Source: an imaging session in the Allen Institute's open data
# The motor cortex neuron that fired after it had been paid

A mouse was offered water for activating one neuron in its motor cortex. The neuron was active for minutes in all, but mostly at the wrong time. It gave a modest pulse that brought the water, faded while the mouse drank, and then, once the licking had stopped, broke into bursts that could go on for more than half a minute. The pauses after drinking held 85% of its activity. The trials, when activity could earn something, held about 5%. Because a new trial could not begin until the cell was quiet, it kept delaying the mouse's next chance of a drink.

Its neighbours followed a different schedule. About half of them formed an ensemble that woke at the start of each trial, and the chosen cell stood largely outside it. This one session shows how different an active neuron can be from a controllable one.

## The circuit and the task

The cells lie about 125 micrometres deep in primary motor cortex, at the top of layer 2/3. Excitatory neurons in this layer combine sensory and frontal input, excite one another, and drive the deeper neurons that carry commands out of the cortex. In this head-fixed, four-month-old female they made GCaMP6s, a protein that brightens for a second or more after a cell fires. Activity is given here as the percentage rise above a cell's resting brightness. Twenty-three hand-picked cells were imaged about 19 times a second, for five minutes before the task and twenty minutes during it.

One of them, the conditioned neuron, was connected to a motorised water spout. Each trial began with the spout withdrawing and a tone sounding. Brightness above a threshold made the spout step towards the mouth about 70 milliseconds later, and the brighter the cell, the faster the steps came. Nine steps within ten seconds brought it into reach. The mouse succeeded on 29 of 74 complete trials. The records do not say how much training it had had.

Other work sets the expectation. Mice typically improve at this task within minutes, and the conditioned neuron increases its activity more than most surrounding cells do (Daie and colleagues, bioRxiv preprint, 2026).

This session had one addition. After every trial the rig commanded a period of blue light, typically 2.5 seconds long, which its log calls photostimulation. It came on as soon as a miss ended, or 2.25 seconds after a reward. The cells dimmed by about 5% when it began, possibly an optical artefact. The mouse had received an unidentified virus six weeks earlier. The light's target is not recorded, so the circuit may have been stimulated or suppressed in every pause.

## The conditioned neuron fired hardest when the drink was over

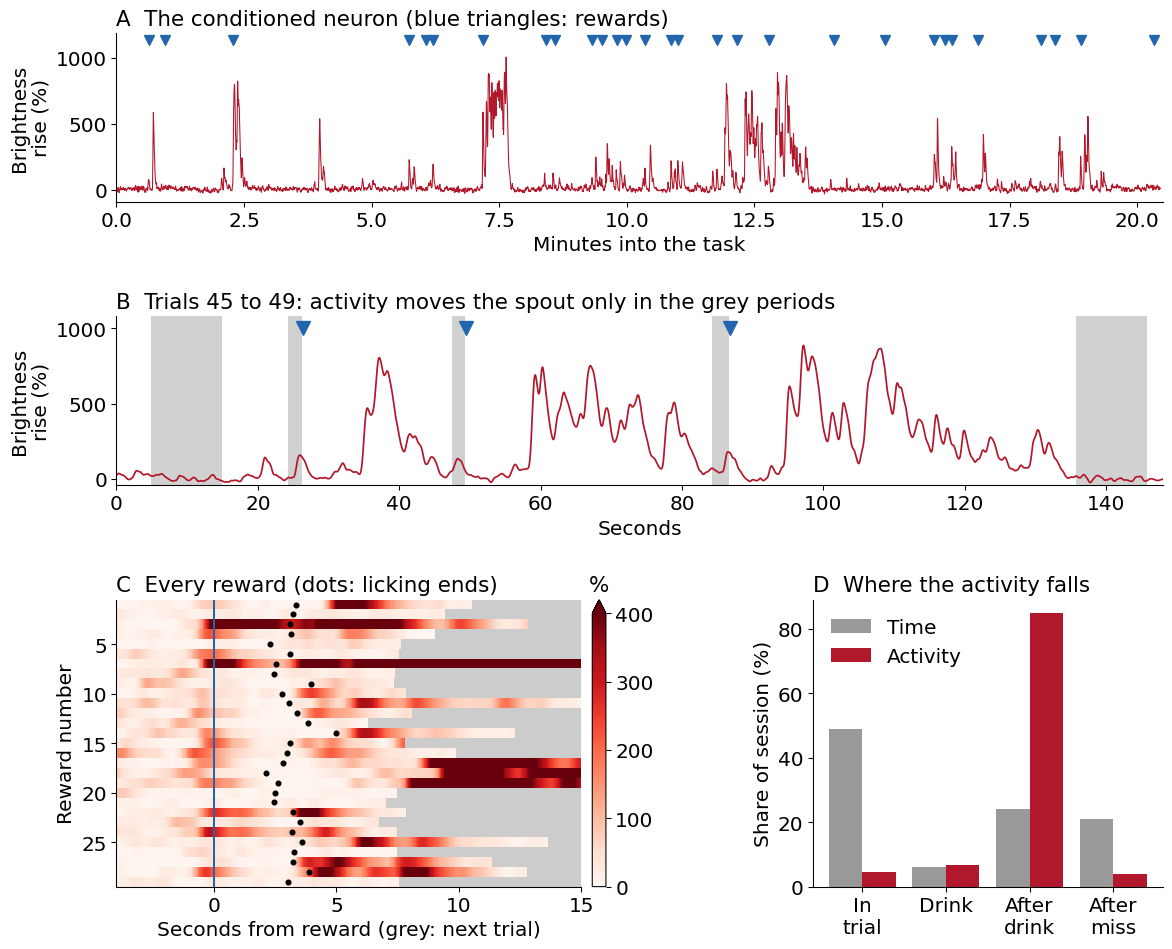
After 18 of the 29 rewards, the conditioned neuron produced a burst that at least doubled its brightness. These bursts peaked at a median of 410%, and the largest reached 1,000%. The pulses that had earned those same rewards had reached a median of 170% by the time the spout arrived.

The late burst was usually a separate event. The mouse licked for about 3.1 seconds after a reward. From half a second to just over two seconds into the drink, the neuron did not begin a single new calcium event on any of the 29 occasions. It started again a median of 3.8 seconds after the reward, half a second after the main run of licks ended. Three times it carried on for 27 to 41 seconds, surging every two to three seconds with little or no licking. Two of these episodes took off only five to seven seconds after the drink.

The pauses after drinking took up 24% of the session and contained 85% of the cell's summed calcium signal, counting only rises above 50%. Trials took up 49% and contained 4.5%. The rules exaggerate this contrast, since a burst ends a trial but prolongs a pause. Yet the effect survives a fairer comparison. In a fixed window of about three seconds, matched for the timing of the blue light, the cell burst after 16 of 29 successes and only 3 of 45 misses. Without the three longest episodes, the pauses after drinking still held 67% of its activity in 17% of the time.

The bursts were expensive. Waiting for them to subside consumed 152 seconds, an eighth of the session. The usual gap from reward to next tone grew from 7.5 to 11.8 seconds when one occurred. Daie and colleagues also found that conditioned neurons delay the next trial, and described this as activity lingering from before the reward. Here the cell typically faded and then started afresh.

What restarts it is a matter for guesswork. Drinks varied little in length, and longer ones were not reliably followed by later bursts (rank correlation 0.02), so the end of licking need not be the trigger. The burst may belong to something the mouse does after a drink, such as mouth movements, grooming or settling its posture. It may instead carry a delayed signal of success. A rebound from inhibition during licking would fit the usual onset, but could hardly sustain firing for 40 seconds.

## The bursts were there from the first reward

The very first reward was followed by a burst of nearly 600%. Bursts followed 4 of 7 rewards early in the session, 11 of 17 in the middle and 3 of 5 at the end. Their likelihood barely changed while performance rose and fell.

The cell had even produced large bursts before the task. For the first three minutes of the preliminary recording it was strongly active only 5% of the time. Then the image was briefly lost, twice, and in the remaining minute and a half the cell was strongly active 48% of the time, with peaks about as large as any in the task. Someone may have been attending to the mouse or the spout, but no behaviour was logged.

Nor did a burst require a strong pulse beforehand. Of 11 rewards won with weak activity or none, 5 were followed by a burst. Stronger pulses did tend to precede stronger bursts (rank correlation 0.46), so the cell's own excitability may contribute. Tissue movement is an unlikely cause: it explained 2% of the variation in this cell's signal, and the brain was slightly steadier than usual while the cell was active. The blue light alone was not enough, because it also followed every miss. But 17 of the 18 bursts began while it was on, so a joint effect of light and reward remains possible.

The simplest reading is that the neuron already had a job, driven by an input that comes on in a particular behavioural state. Whether or not training on earlier days had shaped that job, this day's task did not displace it.

## Control appeared for a few minutes and then faded

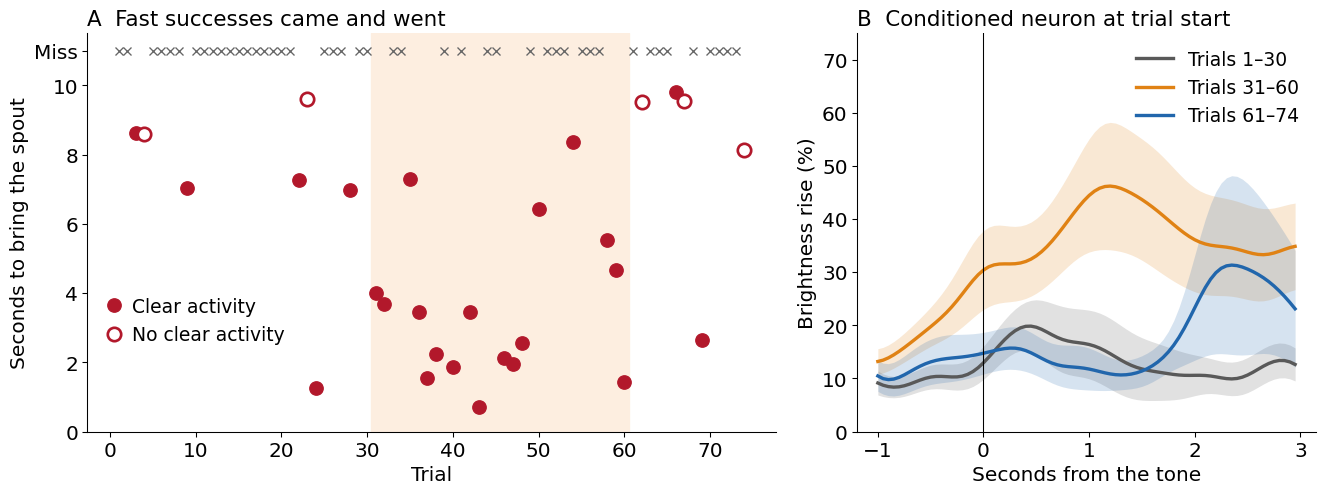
The mouse won 7 of the first 30 trials, 17 of the next 30 and 5 of the last 14. Taken alone, that middle run could be luck: shuffled trial orders gave an equally good stretch 28% of the time. Speed is more convincing. Successes in under five seconds numbered 1, 13 and 1 in the three periods. Such clustering arose in about one shuffle in a thousand, or one to three in a hundred allowing for the tendency of successes to come in runs. The median time to bring the spout went from 7.3 seconds to 3.5 and back to 9.5. The threshold was adjusted early on but did not change after the fifteenth trial.

The conditioned neuron's activity in roughly the first two seconds after the tone followed the same course, averaging 14%, then 40%, then 16% (shading in the figures shows standard errors). Strong trials carried much of that rise, since the median gained only 9 percentage points. The large ensemble of neighbours stayed level, at 56% in the first period and 55% in the second. The improvement was therefore not a general rise in cortical activity. It was not unique to the conditioned neuron either, since a few other cells increased about as consistently.

This resembles the rapid, sparse learning reported for the task, but one observation argues for caution. On 6 of the 15 fast successes, the cell was already active just before the trial began, compared with 4 of 58 other trials. Ten of the 15 came straight after another success. The mouse may have been anticipating the trial. Alternatively, the state that followed one reward may have spilled over and earned the next, making a streak that needs no lasting change in any synapse.

Eleven of the fast successes fell within four and a half minutes, on trials 31 to 48, and the next ten trials had none. Why the streak ended is unknown. The mouse still collected its last rewards within a fifth of a second of the spout's arrival, which argues against simple satiety. The break came just after two consecutive very long bursts had stalled the task. Those delays could have discouraged the strategy, but that is a guess from a single coincidence.

## Much of the spout's movement came from noise

The threshold sat close to the cell's resting brightness, above it by only about one and a half times the size of the random flicker between images. Single noisy images could therefore move the spout. Of 506 steps, 60% came with no clear activity, meaning a sustained rise of at least 50%, within a second on either side. Even on misses the spout made an average of 5.4 of its nine steps. Five rewards arrived with no clear activity at all, each after more than eight seconds.

The cell's resting brightness also crept up by 5 to 8%, while its neighbours' fell by about 13%. Steps during its quiet periods rose from 0.47 to 0.65 per second. This could reflect sparse firing too weak to resolve, or a small shift in focus. It flatters the middle of the session but cannot explain the fast successes. Simulated noise at the observed resting levels won up to about one trial in ten, and never in under five seconds. Every real fast success came with an approximate doubling of brightness or more.

For the circuit, this is a poor teaching signal. The spout often approached when the cell had done nothing detectable, and the cell's largest bursts moved nothing. Plasticity that depends on pairing activity with progress would have had few clean pairings, which may be why control was fragile.

## The neighbours had an ensemble of their own

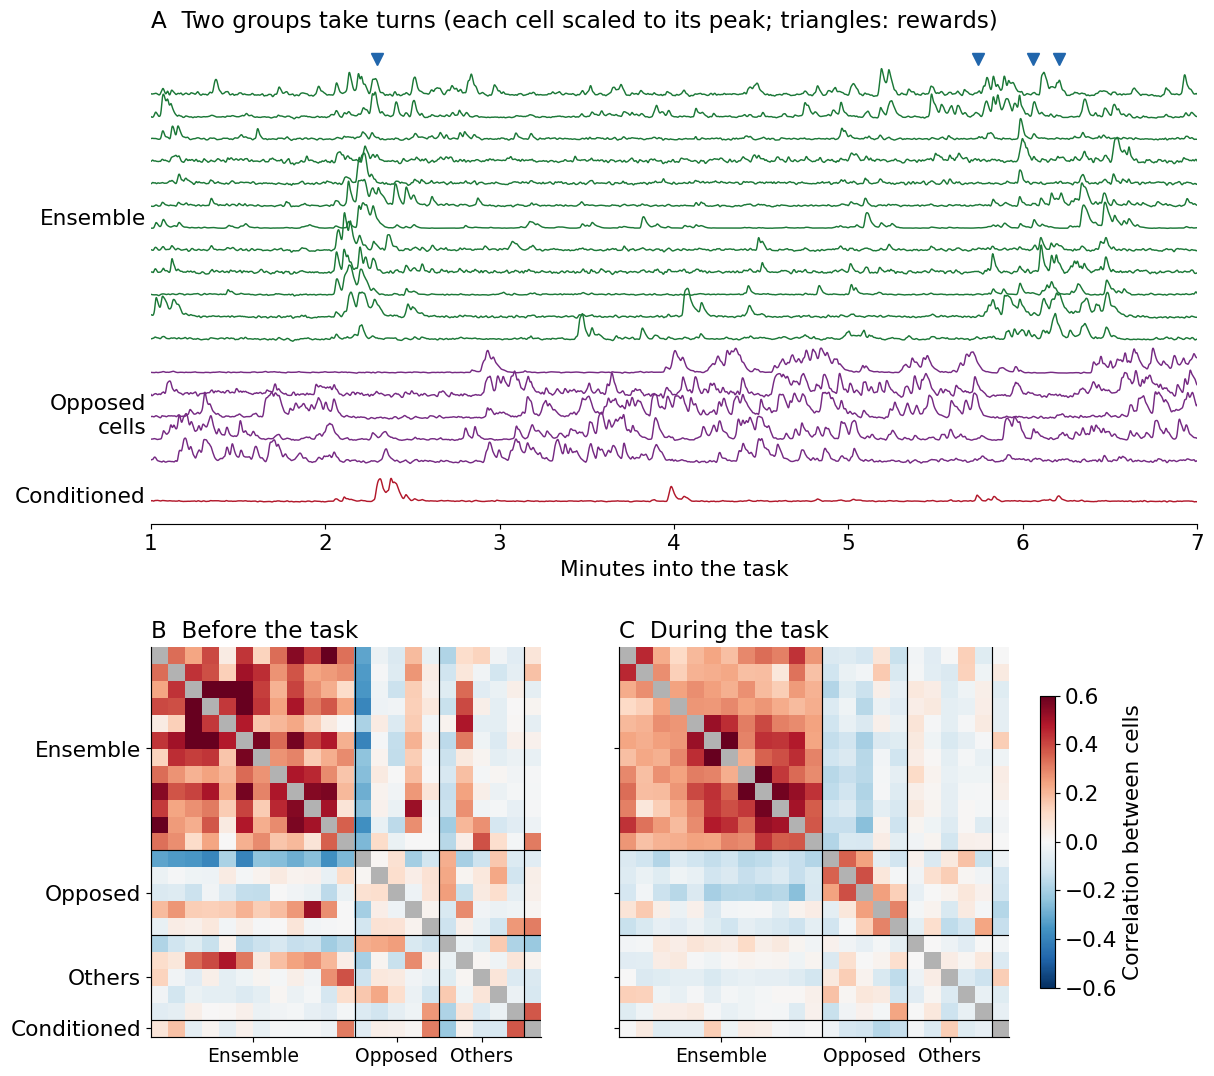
Twelve of the 23 cells rose and fell together. Their average pairwise correlation during the task was 0.31, on a scale where zero means unrelated and one means identical. They were grouped using the task alone, yet in the earlier recording all 66 of their pairings were already positive, averaging 0.34. Across all cells, the pattern of who fired with whom was largely preserved from one recording to the other (correlation 0.68). Shared responses to tones and rewards contributed little: without them the ensemble's correlation was still 0.30.

Five other cells tended to be active when the ensemble was quiet, with a correlation of −0.25 between the two group averages. They were prominent during the long run of misses between the third and sixth minutes. Their grouping was looser and depended on context. They correlated with one another at 0.16 during the task and at only 0.01 before it, when just one of them clearly opposed the ensemble.

The ensemble probably reflects movement or arousal. On 13 occasions at least half its members were strongly active at once, and at those times the brain shifted about 1.0 micrometre between successive measurements, against 0.4 otherwise. That suggests a mouse moving its body. Movement-related activity is known to be widespread in the mouse brain and strong in motor regions (Wang and colleagues, Nature Neuroscience, 2025). The displacement itself explained at most about 15% of any member's signal. A uniform background glow is also a poor explanation, since other cells stayed flat or went the opposite way.

The conditioned neuron belonged to neither group. Its average correlation with ensemble members was zero. On held-out trials, the other cells predicted 3% of its variation, compared with 28% for a typical ensemble member. Within trials it did follow the ensemble weakly (0.25), through either shared drive or stray light from surrounding fibres. But the ensemble was no reliable route to water. Just before the spout arrived, it exceeded its level at the same moment of nearby misses on only 15 of 29 successes. If the ensemble marks the mouse's general efforts, those efforts had little hold on the one cell that counted.

## Trial start woke the circuit, and drinking quieted it

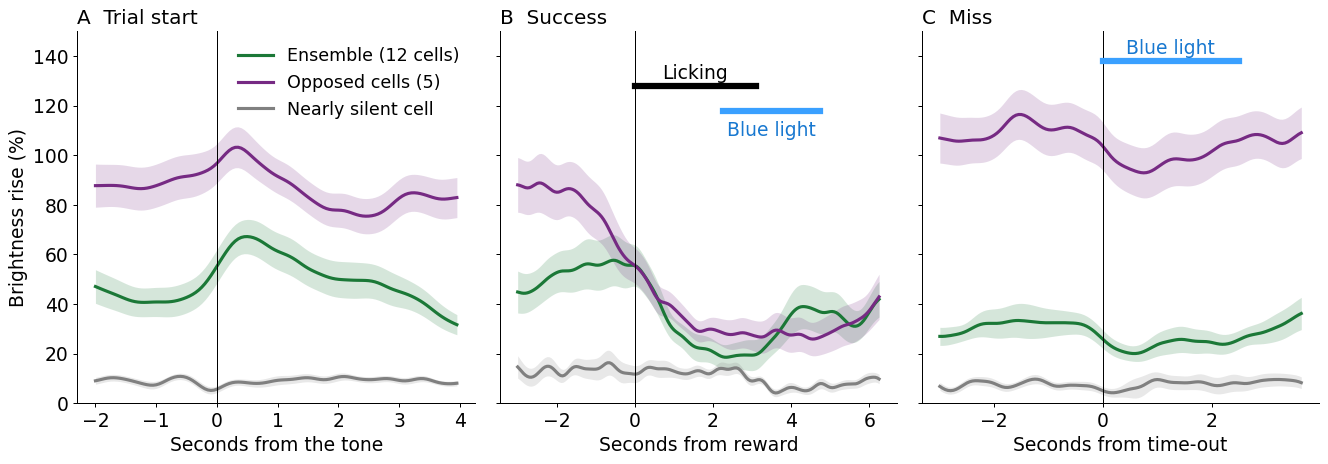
Eleven neighbours brightened reliably at the start of a trial, nine of them ensemble members, and one dimmed. The conditioned neuron rose only slightly, by about 12 percentage points, and mostly after successes. The ensemble's response peaked about 0.4 seconds after the tone, but it was already rising as the spout withdrew, 0.18 seconds before the tone. It was twice as large after a success as after a miss, a rise of 34 percentage points against 17. After a success the spout leaves from right beside the mouth, so touch or a reaction to its departure may matter as much as the sound.

Drinking had the broadest effect of any event. Calcium events in the 22 neighbouring cells fell from 3.8 per cell per minute in the rest of the session to 1.0 during early licking. At least twelve of the 23 cells became reliably dimmer than they had been just before the reward, and none became reliably brighter. The ensemble fell from 56% to 21%, and the opposed cells from 71% to 29%. The opposed cells began their decline more than a second before the water, while the spout was still approaching.

The fall came before the blue light, and calcium events did not thin out when a trial simply ran out of time. A nearly silent cell held its brightness through early licking, which argues against the tissue having been pushed out of focus.

Vigorous licking, at six to seven licks a second, thus coincided with one of the quietest states of these cells. They probably serve something other than the tongue, perhaps limbs or posture that become still while the mouse drinks. They could be losing excitation or receiving active inhibition. Calcium signals from excitatory cells cannot tell the two apart.

## Three cells kept unusual schedules

One neuron was active for 79% of the first two minutes of the preliminary recording, peaking near 900%, and for only 0.5% of the task. It is the nearly silent cell mentioned above. It fell quiet several minutes before the first trial, so the task did not switch it off.

The most persistently active cell, a member of the opposed group, was almost silent for the first three minutes of the task and then active for half the remaining time. Two to four seconds after a miss it was active on 28 of 45 trials, not far above its usual share; at the same delay after a reward, on 1 of 29. The contrast thus comes mainly from silence around the reward, rather than from a signal of failure. The cell was also busy before the task, when there was nothing to fail at, and it followed brain position more closely than any other cell. It may mark a posture or waiting state that drinking interrupts.

A third cell stayed at more than 200% on average through two of the conditioned neuron's three longest episodes, but largely sat out the other. Similar-looking bursts in one neuron could therefore accompany different states of the surrounding circuit.

These three, singled out for their oddity, hint that slow changes of state, lasting tens of seconds to minutes, influence which neurons in this layer are available to fire. A few minutes of spontaneous activity can give a misleading picture of how a cell will behave in a task.

## What remains open

These are 23 selected cells in one mouse on one day, so the fractions are not a census of layer 2/3. The mouse's face was filmed, but neither that video nor the cells' positions were available, so movement and arousal are inferred and the effect of distance is unknown. The best-supported result is that the conditioned neuron burst after rewards and seldom after misses. The video, together with water given outside the task and without blue light, would show whether the bursts mark a success, the end of a drink or an effect of the light on a freshly rewarded circuit.

